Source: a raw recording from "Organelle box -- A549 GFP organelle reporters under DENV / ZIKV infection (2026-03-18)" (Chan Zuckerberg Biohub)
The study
Live A549 human lung adenocarcinoma cells, each well carrying one GFP-tagged organelle marker, were imaged every 6 h on a spinning-disk confocal in two uninfected wells, a dengue-virus well and a Zika-virus well.

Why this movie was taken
It is one of 8 fields from the dengue well (C2) with this marker, part of a systematic collection allowing organelles to be compared between conditions; it was not chosen for what it shows and may be uneventful. Left panel: GFP-tagged TOMM70 (mitochondrial outer membrane), maximum projection that may not span the cells' whole depth, gamma 0.7, brightest parts can saturate. Right panel: label-free phase of the same field, one plane. Four frames at 0, 6, 12 and 18 h after the first frame; filming began a few hours after virus was added, dose not given. 0.353 µm per pixel. No channel reports which cells are infected. Cells can move, divide or detach unseen between frames. Bleaching, drift and focus are uncorrected. Fields of one well may overlap and are not independent replicates.

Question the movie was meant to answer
Do the mitochondrial marker's distribution and brightness, or the cells' number and shape, change over 18 h in the dengue-virus well, and if so how?

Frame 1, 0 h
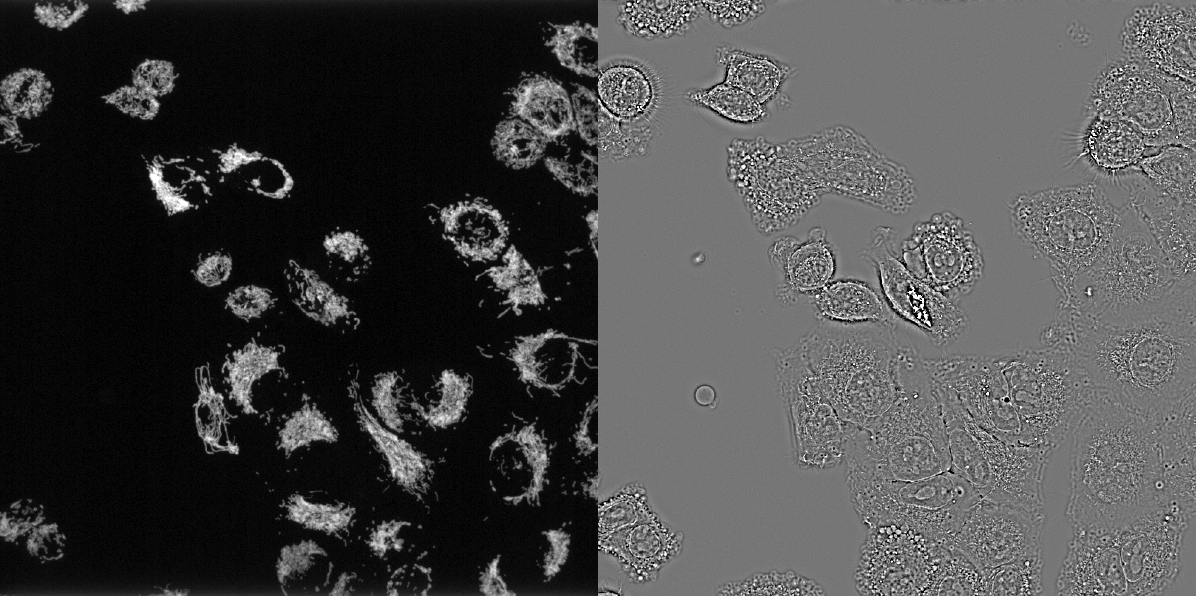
These A549 lung carcinoma cells carry GFP on TOMM70, an outer-membrane receptor that takes chaperone-bound precursor proteins and passes them to the TOM import channel, so the signal outlines the mitochondria themselves. Fusion, fission and transport along microtubules continually reshape this network to match energy demand. In other work, TOMM70 also helps relay antiviral signalling from MAVS [PMC7583919]. Dengue replicates on ER membranes that contact mitochondria, and has been reported both to elongate them by restraining the fission protein DRP1 and, in A549 cells, to impair fusion by cleaving mitofusins [PMC4696832]. The time course asks whether either change, or cell loss, develops here.

A few hours after virus addition, most cells hold dense mitochondrial networks of short, distinct tubules, gathered in crescents or rings around unlabelled nuclei, with stray tubules reaching outward. Cells already differ: one at the edge of the central patch has long, sparse filaments, while a neighbouring pair above the patch is about one and a half times as bright as a typical cell, probably from higher expression or denser packing. In phase, most cells are flat and attached in patches with open space to spread into. Two large cells, at the far-left edge and on the margin of the upper right-hand group, have rounded up on fans of retraction fibres with mitochondria spread through the cell body, as in mitosis, though loosening adhesion is also possible. None of this identifies infected cells; it is the baseline.

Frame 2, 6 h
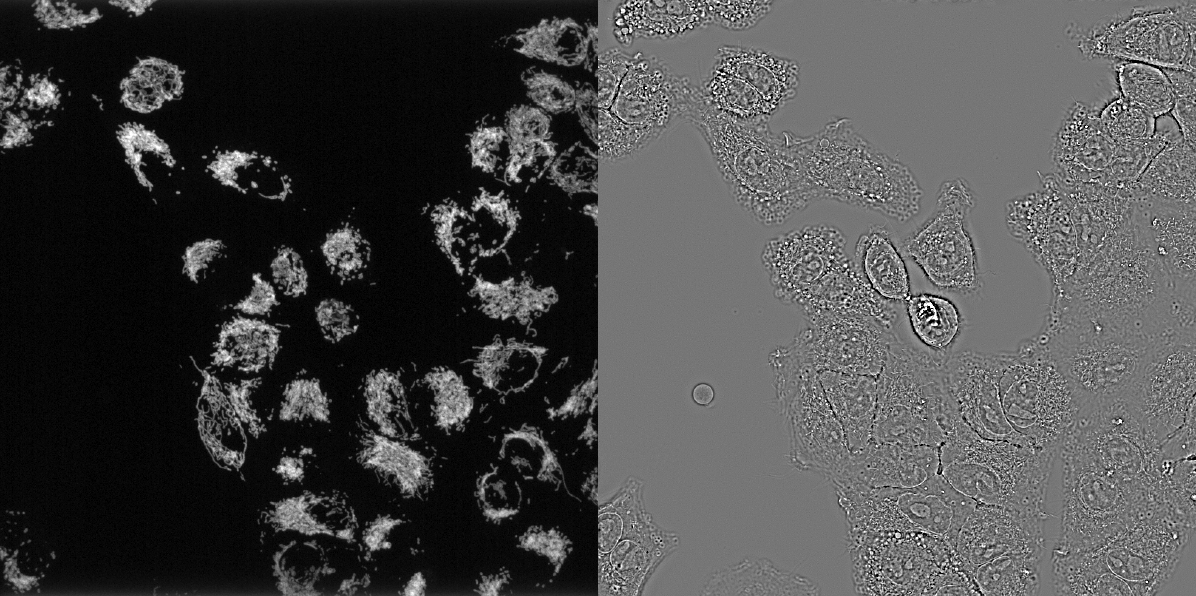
The cells are dividing and spreading, with no sign of collective mitochondrial collapse; they now cover about 57% of the field, up from 51%. The rounded cell at the far-left edge has been replaced by two flat cells sharing a border, and a large cell in the right-hand sheet by two neighbours, each with its own mitochondrial ring. Above the patch, the spindle-shaped cell with phase-dense contents has given way to a rounded cell that holds those contents and an oval cell touching it at a single point. The two together carry about as much TOMM70 signal as the spindle did, so they are probably sisters, with one keeping the dense material. The left part of the central patch also appears to hold new small cells behind sharp borders, and the rounded cell in the upper right-hand group has given way to flatter neighbours. All of this fits proliferation, although lineage is inferred across six hours.

Most cells still hold tubular networks of similar brightness, with their crescents redistributed, as expected when migrating cells shift their nucleus and microtubules. The long-filament cell keeps its filaments. The brightest pair remains the brightest: each cell keeps its total signal, and the small loss of peak brightness in one accompanies a less tightly packed cluster. In its partner, the mitochondrial ring around the nucleus has broken into dots and short pieces, a local fission event or transport of mitochondria to one side. Neither can be assigned to dengue.

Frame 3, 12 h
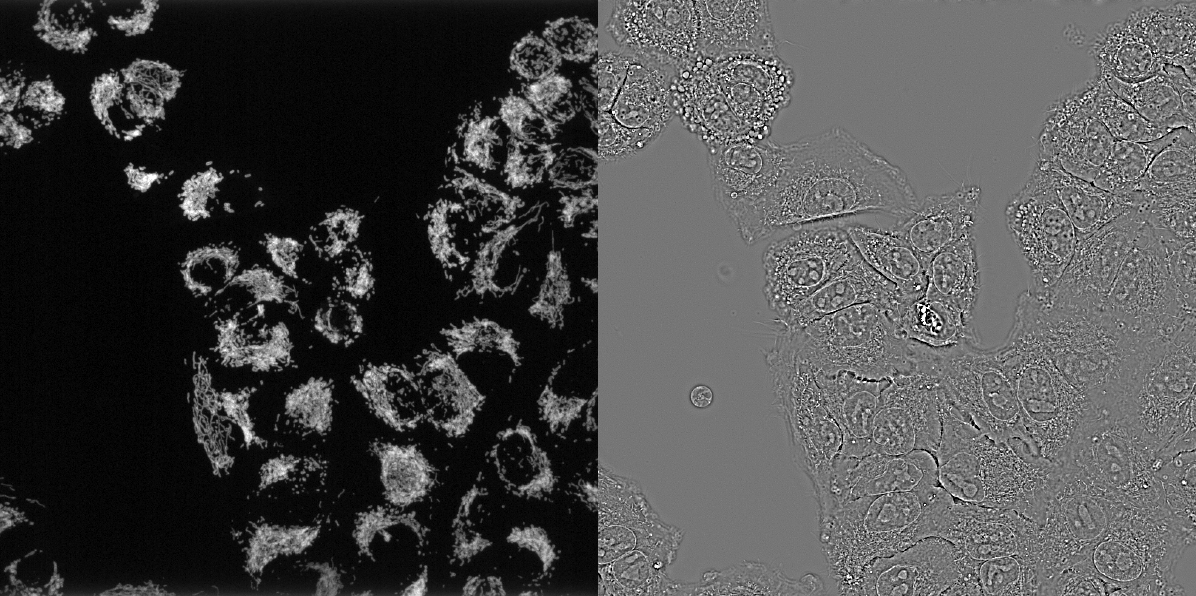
The population is still growing and closing ranks, now covering about 63% of the field. At the top of the central patch, the teardrop-shaped cell has been replaced by two flat cells, each with its own mitochondrial cluster, so it probably divided. The oval cell beside it has flattened against its neighbours, as a daughter does when it re-spreads after division. Its probable sister, the rounded cell, keeps the phase-dense contents and a mitochondrial ring; those contents may be vacuoles, engulfed debris or damage, and have not stopped the cell staying attached. Lower down, the open channel between the patch and the right-hand sheet has closed.

One member of the bright pair has probably divided too. Where it lay there is now a compact bright cluster beside one nucleus, and a second bright crescent around an additional nucleus lies against the dimmer pair above. Their combined TOMM70 signal matches the single cell's at six hours, so its mitochondria look shared out rather than lost. The partner has spread widely and gathered nearly all its mitochondria to one side of the nucleus, leaving a few dots opposite, with no loss of total signal. In the right-hand sheet, some cells show long, aligned tubules, perhaps because stretching cells draw mitochondria along microtubules; fusion is also possible. Elsewhere, networks are redistributed at similar brightness, and no common dengue response is evident.

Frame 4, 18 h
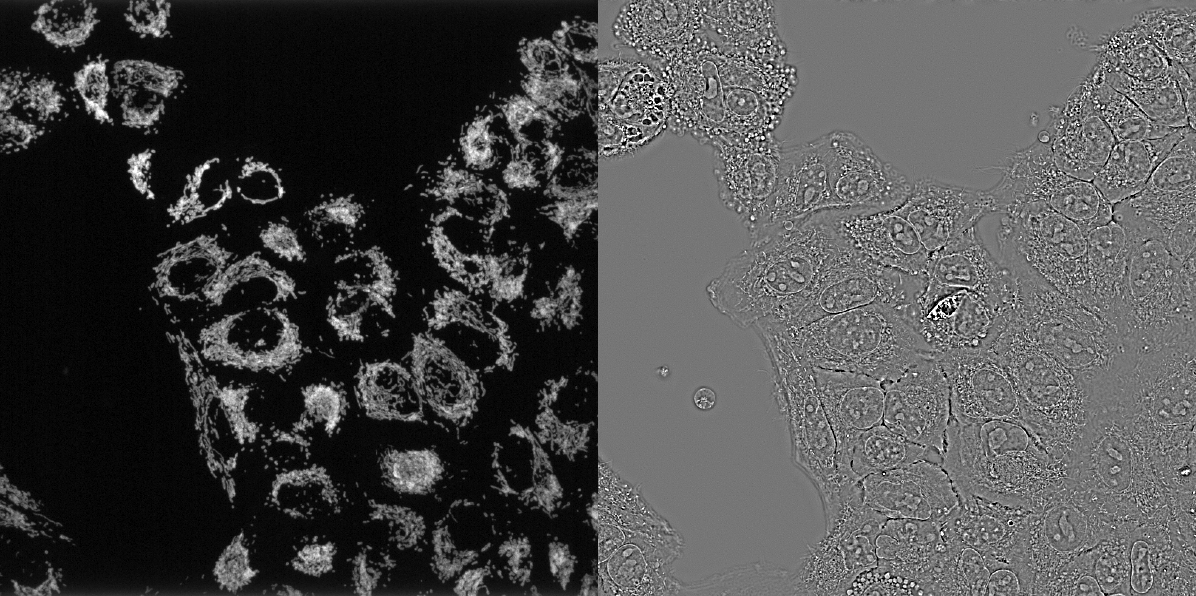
The cells keep spreading, and the population is joining up rather than thinning: the central patch now meets the right-hand sheet across its upper gap, and coverage reaches about 66% of the field. Where the broad bright cell lay, two nuclei sit side by side, one within a mitochondrial crescent and the other in a thin ring. That cell therefore probably divided, and its daughters' mitochondria form continuous bright tubules again, so the earlier scattered pieces did not mark a failing cell.

Several cells now show longer, better separated tubules, clearest in the adjoining central pair. There the mitochondria occupy more area at lower brightness, so flattening of the cells probably accounts for much of the change by spreading overlapping tubules apart; fusion or reduced fission, including dengue-induced elongation, remains possible but untested. The patch-edge cell has stretched thin along the border, and its network is now aligned but broken into shorter lengths. In contrast, one far-left cell has filled with large vacuoles, and its lower neighbour has some as well. The mitochondria there are short and somewhat more dispersed, probably pushed apart by the vacuoles since they were already short, which suggests local stress. The phase-dense contents persist beside a nucleus in a flatter area, so re-spreading of that cell or uptake by a neighbour are both possible. With most networks still intact and similarly bright, these 18 h show no uniform mitochondrial response or visible wave of death.

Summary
TOMM70 receives precursor proteins at the mitochondrial outer membrane, so its GFP tag traces a network shaped by fusion, fission and microtubule transport. At 0 h, most of these A549 cells held dense networks of short tubules around the nucleus; a neighbouring pair was brightest, one edge cell had long filaments, and two cells were rounded as in mitosis. By 6 h, several cells had probably divided, including the far-left rounded cell, a cell in the right-hand sheet and a spindle-shaped cell with phase-dense contents. By 12 h, a teardrop-shaped cell and one of the bright pair had probably divided too, and some right-hand cells showed longer, aligned tubules. By 18 h, the patch had joined the right-hand sheet and the other bright cell had apparently divided. Tubules looked longer in several flattened central cells, while a far-left cell was full of vacuoles. Throughout, the cells rearranged and shared out their networks as they spread and divided, without collective collapse.

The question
Cell number and coverage increase: roughly 40 cells become roughly 55 by eye, counting those cut by the field edge, and cells cover 51, 57, 63 and 66% of the field in turn. Cells generally flatten and pack together. Mitochondria stay mainly perinuclear. The area they occupy grows about 1.5-fold and their mean brightness falls by about 9%, without a consistent change in tubule length across the field. Four uninfected fields behave similarly: mitochondrial area grows 1.5- to 1.7-fold and brightness changes from a 19% fall to a 1% rise. Nothing here therefore stands out as a dengue effect. With four frames, one field and no infection marker, small effects or effects confined to a few infected cells would be missed.

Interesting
1. One cell at the patch edge has long, sparse filaments from 0 to 12 h, then stretches along the border by 18 h with its network aligned but in shorter lengths. Its fission may be low at first, or tension at the edge may shape the network. The shapes are clear, the cause is not. Staining for active DRP1, tubulin and dengue antigen, and comparing edge cells in uninfected wells, would help.

2. Both cells of the brightest pair probably divide, one between 6 and 12 h and the other between 12 and 18 h, and the total TOMM70 signal of each family is kept or rises. The second cell's mitochondria break up and gather to one side beforehand and are continuous in its daughters, which suggests reversible remodelling. Confidence is moderate, because lineage is inferred across 6 h gaps. Imaging every few minutes with a potential dye and a second mitochondrial marker would test it.

3. A far-left cell, in the group formed by the early probable division, becomes packed with vacuoles by 18 h. Swollen ER, macropinosomes or lysosomes could cause this; dengue is only one possible trigger, since smaller vacuoles also appear in some uninfected cells by 18 h. The vacuoles are clear, their identity unknown. ER, endosomal and lysosomal markers with viral antigen staining would test it.

